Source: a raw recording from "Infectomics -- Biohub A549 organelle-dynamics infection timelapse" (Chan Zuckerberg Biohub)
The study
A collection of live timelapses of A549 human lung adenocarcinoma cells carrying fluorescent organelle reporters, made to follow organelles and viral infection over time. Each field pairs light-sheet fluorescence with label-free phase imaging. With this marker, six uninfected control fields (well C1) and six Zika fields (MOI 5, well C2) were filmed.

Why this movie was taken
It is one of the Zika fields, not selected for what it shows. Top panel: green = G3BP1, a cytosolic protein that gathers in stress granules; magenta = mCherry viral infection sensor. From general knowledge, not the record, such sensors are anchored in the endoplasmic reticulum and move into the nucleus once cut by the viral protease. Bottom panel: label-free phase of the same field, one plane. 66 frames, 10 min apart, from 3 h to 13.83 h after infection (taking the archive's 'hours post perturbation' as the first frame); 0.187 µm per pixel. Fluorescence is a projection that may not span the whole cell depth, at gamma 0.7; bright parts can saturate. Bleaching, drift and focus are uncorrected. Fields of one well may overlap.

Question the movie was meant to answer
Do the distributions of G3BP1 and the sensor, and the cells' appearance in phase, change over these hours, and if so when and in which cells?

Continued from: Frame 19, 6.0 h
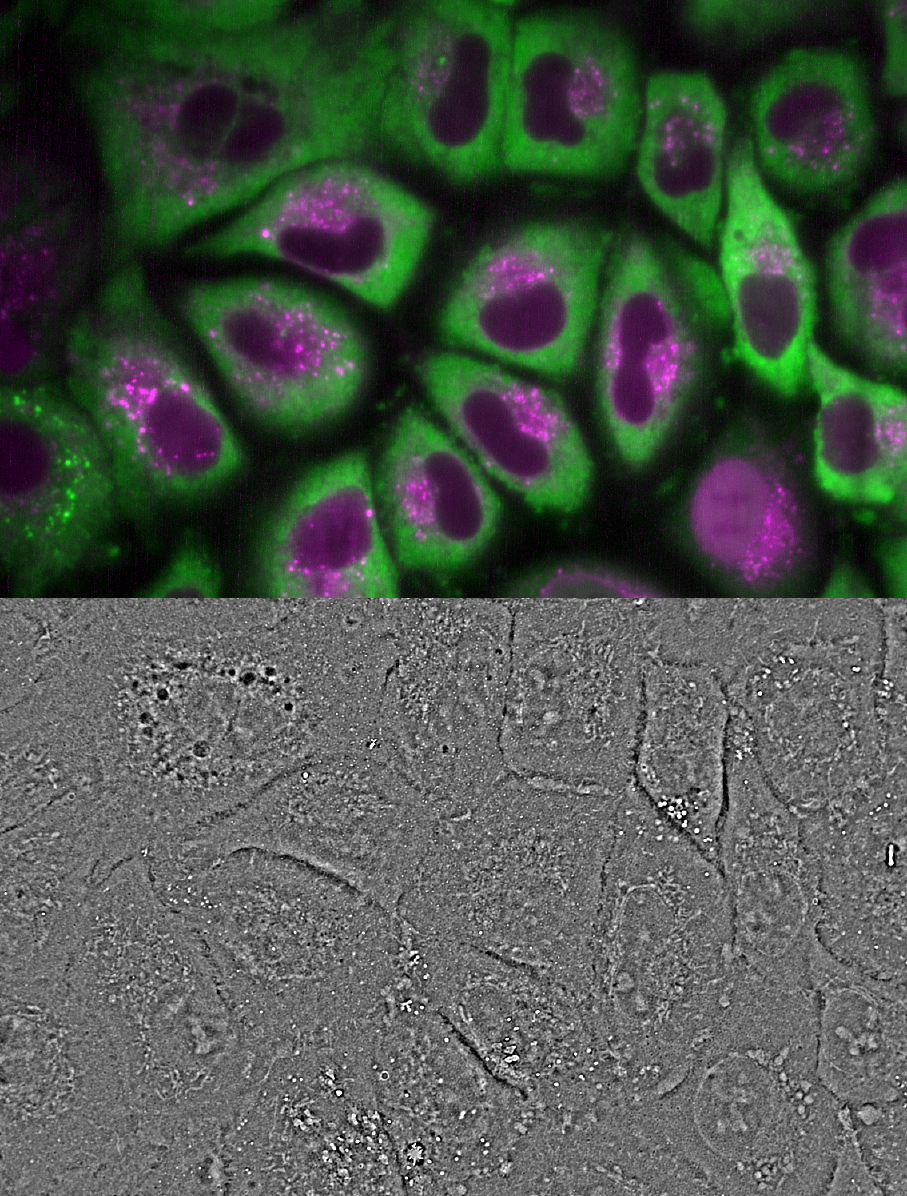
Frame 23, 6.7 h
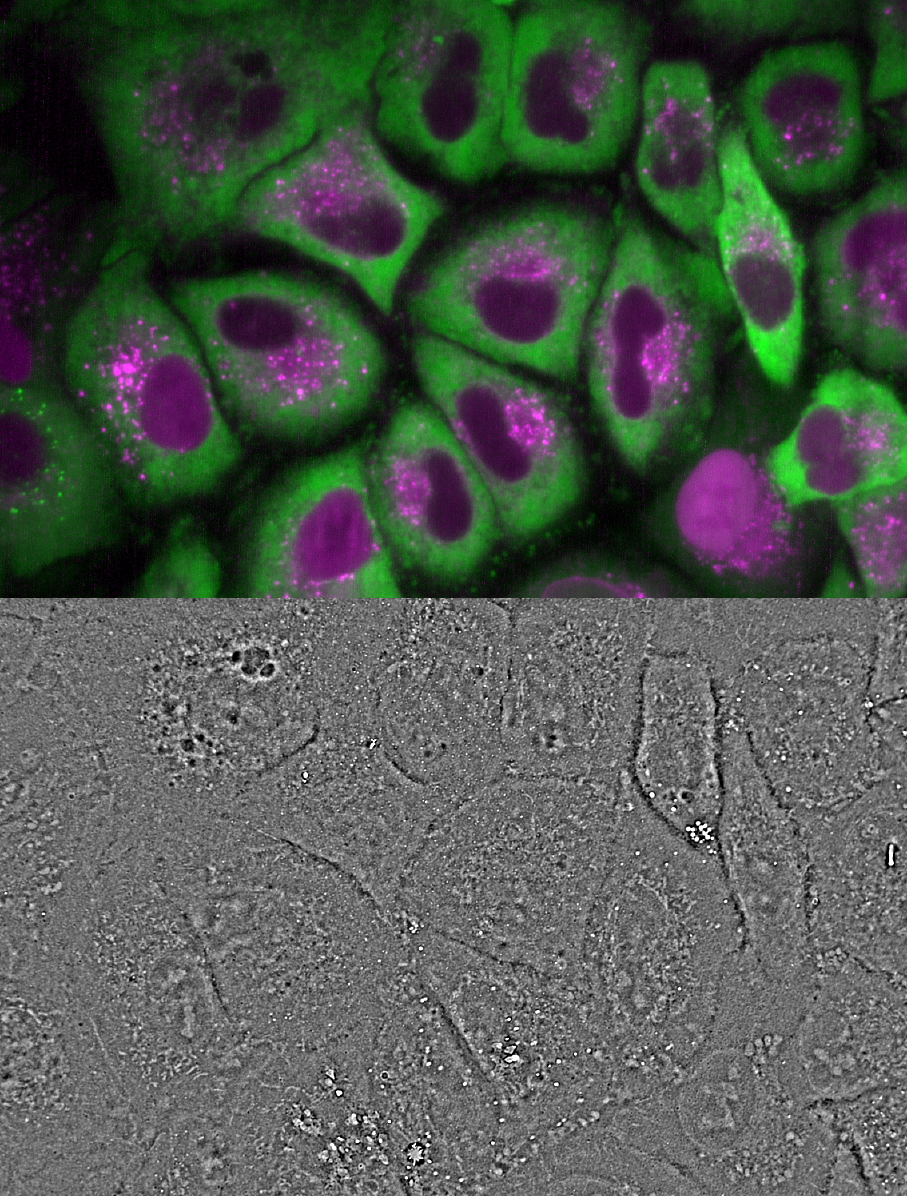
Viral protease activity now becomes detectable in several cells within the same hour, probably because cells infected together cross the detection threshold at different times. The weakly expressing cell's nucleus keeps filling with sensor. Both daughters of the first division, the puncta-rich cell and the lobed cell at the lower edge, now have clear nuclear gains, as does the lower daughter of the second division, whose nuclear signal has about doubled since 6.0 h. Untouched neighbours between them stay dark, so a general rise in background is unlikely. These cells stay attached with smooth G3BP1, so cleavage can be detected without visible granules.

In the granule-bearing cell, granules thin out by 6.2–6.3 h, losing roughly half their total brightness, but many persist at 6.7 h. Partial dissolution, viral restraint of assembly or focus could explain this. Its nucleus meanwhile becomes clearly richer in sensor than its cytosol, so cleavage and granules now coexist in this cell.

The vacuolated cell's vacuoles gather beside its nuclei, where some may be fusing.

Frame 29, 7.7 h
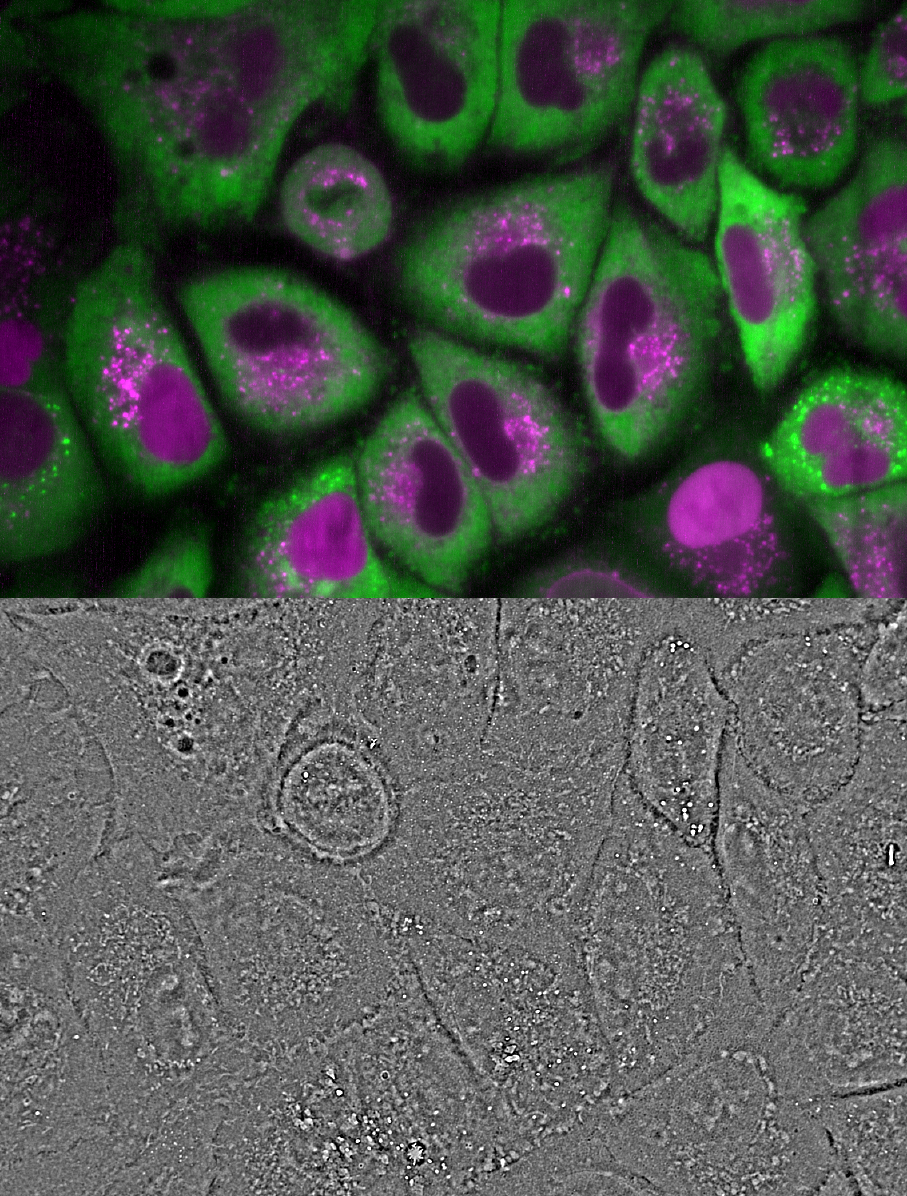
Infected cells are now moving from protease activity into a stress response. The lower daughter of the second division, whose nucleus has been filling since about 6.5 h, develops abundant G3BP1 granules abruptly by 7.5 h. The lobed cell at the lower edge, whose nucleus had filled earlier, develops granules by 7.7 h. In both, cleavage is detectable about an hour or more before granules, perhaps because viral RNA must accumulate before PKR stalls translation. The first granule-bearing cell keeps its granules at a steady, reduced number while its nuclear sensor climbs to several times its cytosolic level.

The elongated upper daughter's nucleus also gains sensor steadily, with smooth G3BP1. So do the edge cell beside it and the rounded, low-expressing cell above it, so the responding group is growing.

The cell below the vacuolated one, whose nucleus had stayed dark, rounds up by 7.7 h. Cytosolic G3BP1 now surrounds an irregular dark central structure, probably condensed chromosomes, and its smooth outline favours mitosis over death.

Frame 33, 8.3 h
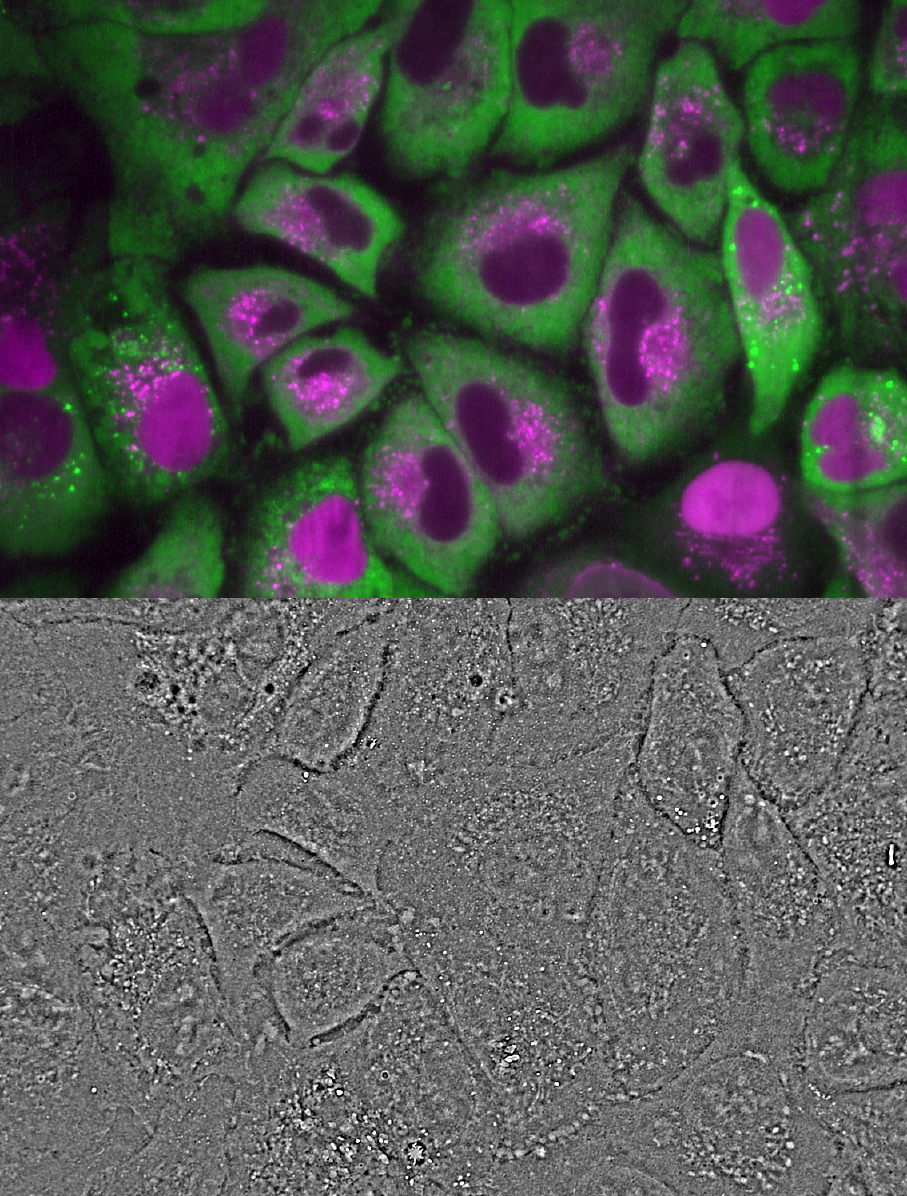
Two responses now run side by side: cells without detectable cleavage keep dividing, while more cells with nuclear sensor form stress granules. The rounded cell completes its division by 7.8 h, confirming mitosis. The dark-nucleus cell below it is still in interphase at 8.0 h, rounds up around a plate-like dark band, probably aligned chromosomes, by 8.2 h, and is two daughters by 8.3 h. Both pairs' nuclei exclude G3BP1 again and remain low in sensor, although undetected infection is possible.

The puncta-rich cell, its nucleus filling since about 6 h, forms granules by 8.2 h as its diffuse G3BP1 drops by nearly half, as expected if protein moves into condensates. It follows its lobed sister by about half an hour. The elongated daughter of the second division also forms granules by 8.2 h, and they enlarge by 8.3 h. Cleavage thus precedes granules in two more cells, consistent with a delayed translational arrest. In the elongated cell's sister, granules become fewer and cluster beside the nucleus, perhaps by fusion or partial dissolution.

The vacuolated cell's two nuclei now also hold clearly more sensor than its cytosol, still without granules.

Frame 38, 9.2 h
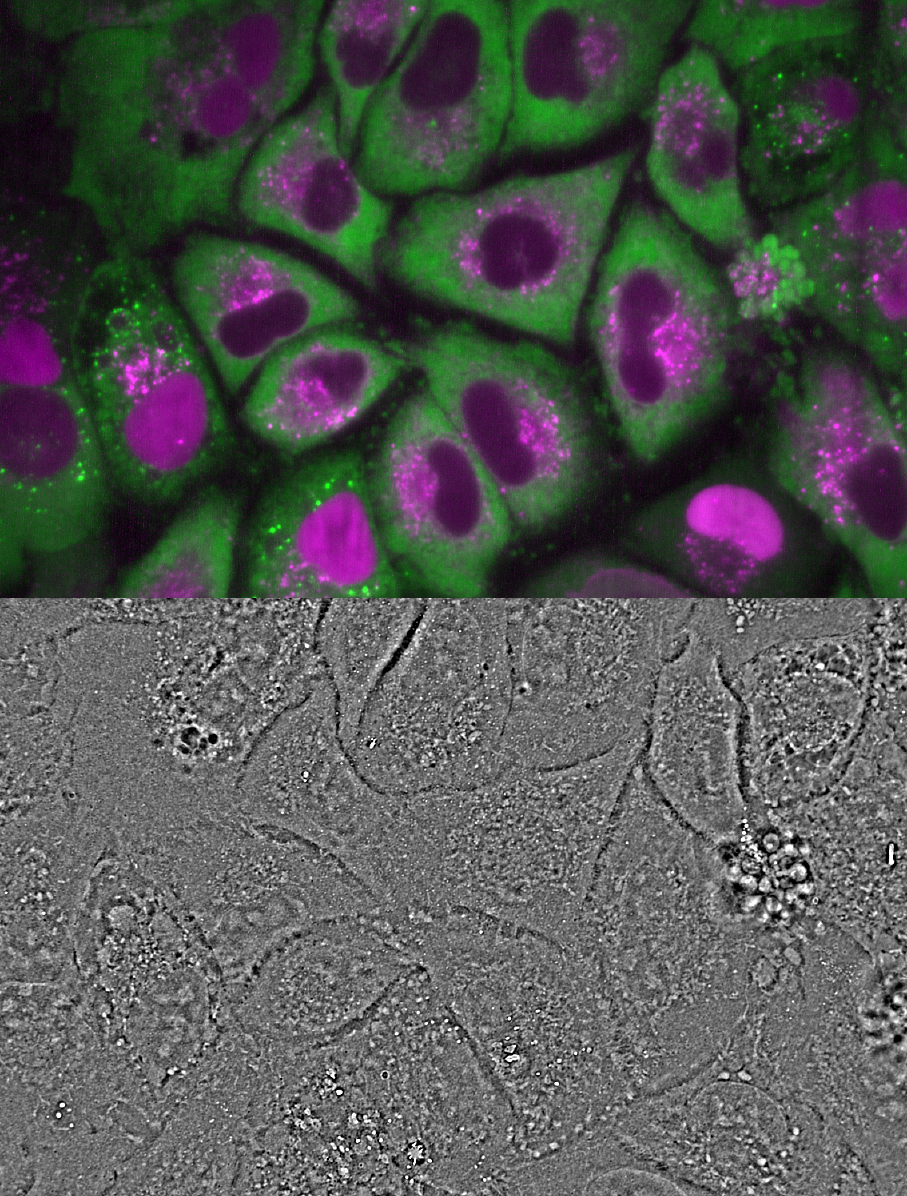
Two infected sister cells now die abruptly, both daughters of the second division. The lower one, with nuclear sensor and clustered granules, is intact at 8.7 h but a cluster of G3BP1-filled blebs by 8.8 h. Its elongated sister keeps its shape through 9.0 h and collapses the same way by 9.2 h, with bright, refractile blebs in phase. This favours apoptosis, in which caspases drive cortical contraction and blebbing; retained G3BP1 argues against immediate lysis. In the elongated cell, granules become sparse before collapse, so they need not persist until death. Related timing may reflect shared inheritance or infection history.

A dark-nucleus neighbour spreads into the first vacated space. The weakly expressing cell survives with a brighter nucleus, so sensor level alone does not predict death.

Two more sensor-positive cells join the granule-formers. The edge cell beside the elongated sister shows granules by about 8.7 h. The rounded cell above it, whose nucleus had filled with sensor over the preceding hours, loses diffuse G3BP1 and shows scattered granules by 9.0 h, while phase becomes strongly textured. Cleavage again comes first, though thinning or focus could add to the dimming.

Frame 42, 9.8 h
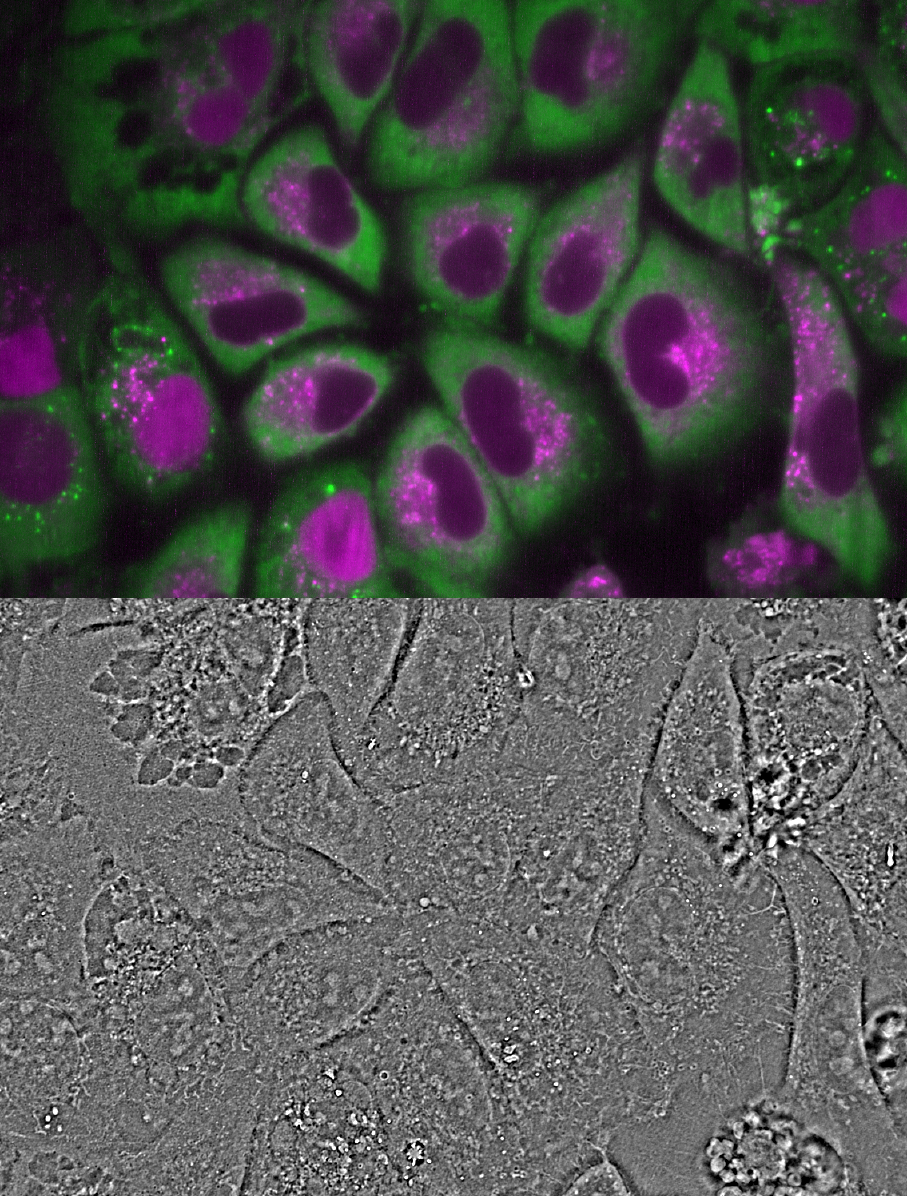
The weakly expressing cell now dies. Its sensor-filled nucleus and attached body persist through 9.7 h, then collapse by 9.8 h into a compact remnant with clustered sensor and refractile blebs, most consistent with apoptosis. Its survival at 9.2 h was therefore only a delay, although it outlasted cells with less nuclear sensor.

The central dark-nucleus cell instead divides. By 9.3 h it is round and in anaphase, with two dark chromosome plates separated by cytosolic G3BP1; by 9.5 h it is two daughters, whose nuclei enlarge while remaining low in sensor. The neighbour beside the vacated space elongates.

The vacuolated cell, whose two nuclei remain rich in sensor, develops many large G3BP1-free compartments by 9.7–9.8 h, mostly around the rim of its granular central cytoplasm. Macropinosome fusion or ER swelling could produce them; in other work Zika causes ER-derived vacuolation (PMC6971992), but this cell had vacuoles early. Granules become sparser in the puncta-rich cell and the lobed cell at the lower edge, perhaps through dissolution or focus.

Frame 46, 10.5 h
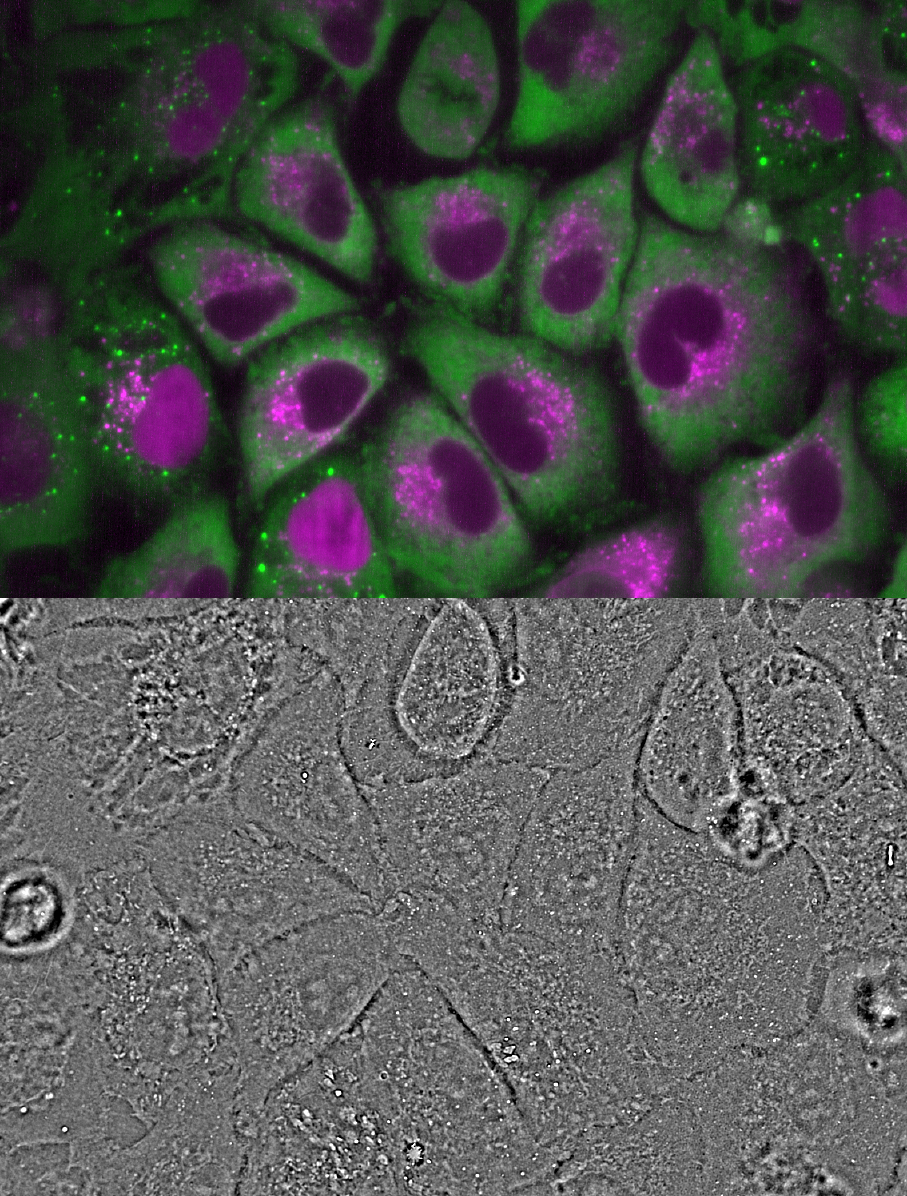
The infected cells are still splitting between arrest and death, while neighbours without detectable cleavage keep dividing and close the gaps. The vacuolated cell, sensor-positive in both nuclei, now joins the granule-formers: small scattered G3BP1 granules appear at about 10.0 h and are brighter by 10.5 h. Its large compartments lose their outlines in phase but still exclude G3BP1. Cleavage precedes visible granules here by well over an hour, and this swelling has so far been survivable. Granules also become more numerous again in the puncta-rich cell, so their earlier thinning was not lasting.

A strongly sensor-positive cell at the field edge loses its nuclear signal and blebs by 10.0 h, then becomes a compact refractile body, probably through apoptosis.

The low-sensor cell in the upper row rounds up between 10.3 and 10.5 h around a dark irregular centre, probably condensed chromosomes in mitosis. The elongated cell shortens and spreads where the weakly expressing cell died. That cell's remnant fades from fluorescence but stays as a refractile body in phase, so it has probably been lifted above the imaged depth rather than engulfed. The large cell with the indented nucleus fills the adjoining space.

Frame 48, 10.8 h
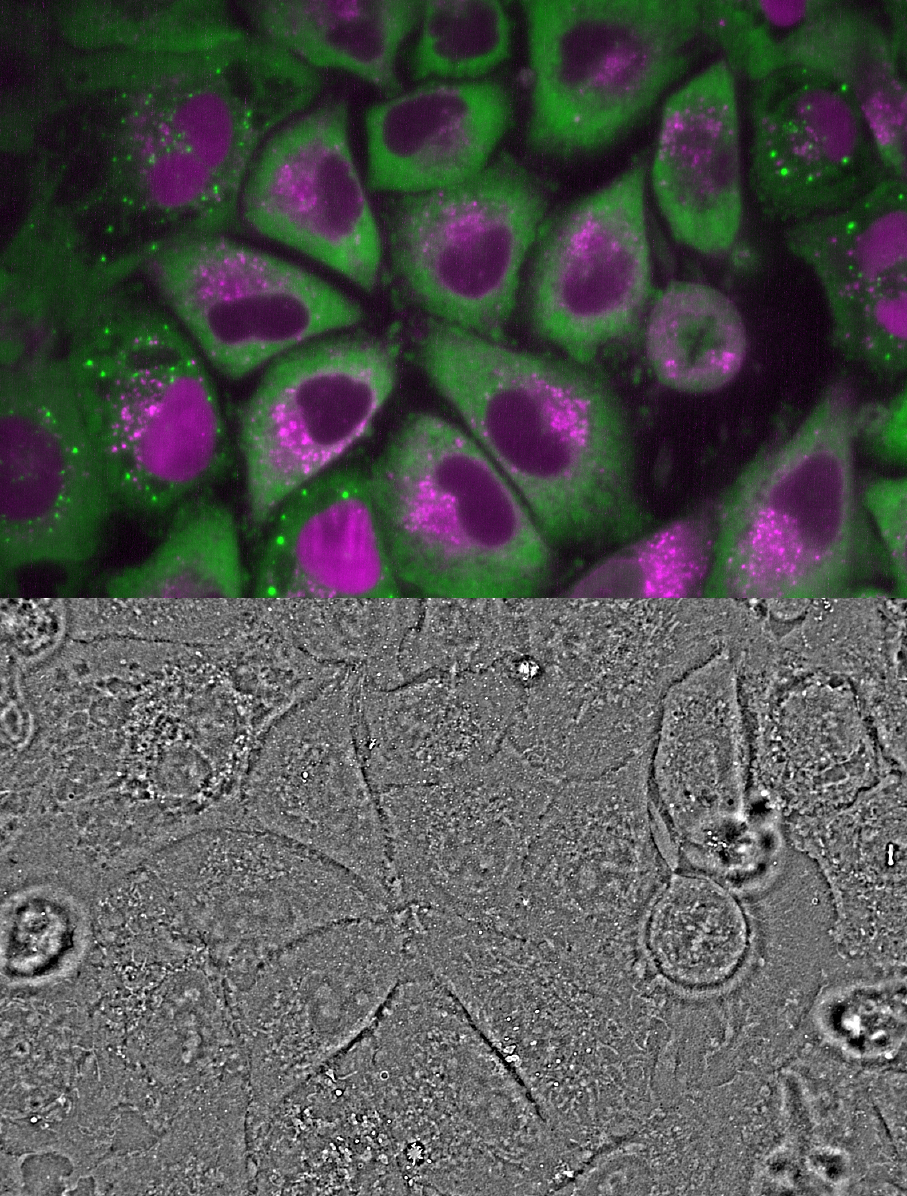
Low-sensor cells keep cycling beside arrested, infected neighbours. The upper-row cell completes division: by 10.7 h two compact daughters replace it, and by 10.8 h their enlarged nuclei exclude G3BP1 again, confirming mitosis.

The large indented-nucleus cell, not the one that divided at 4.3 h, then enters mitosis. At 10.7 h it is still spread and its nucleus is cleft into lobes with sensor puncta pressed between them. Ten minutes later it is a sphere, its envelope open and G3BP1 surrounding a dark irregular centre, probably condensed chromosomes. Puncta now form two clusters, perhaps gathered toward the spindle poles. Rounding probably combines adhesion release with cortical tension, and vacates most of the gap it had just filled. Its smooth outline argues against apoptosis.

The sensor-positive cells keep their granules and survive, including the vacuolated cell. The apoptotic remnant beside the elongated cell loses G3BP1 signal while staying refractile, perhaps through late membrane leakage or proteolysis, though focus could contribute.

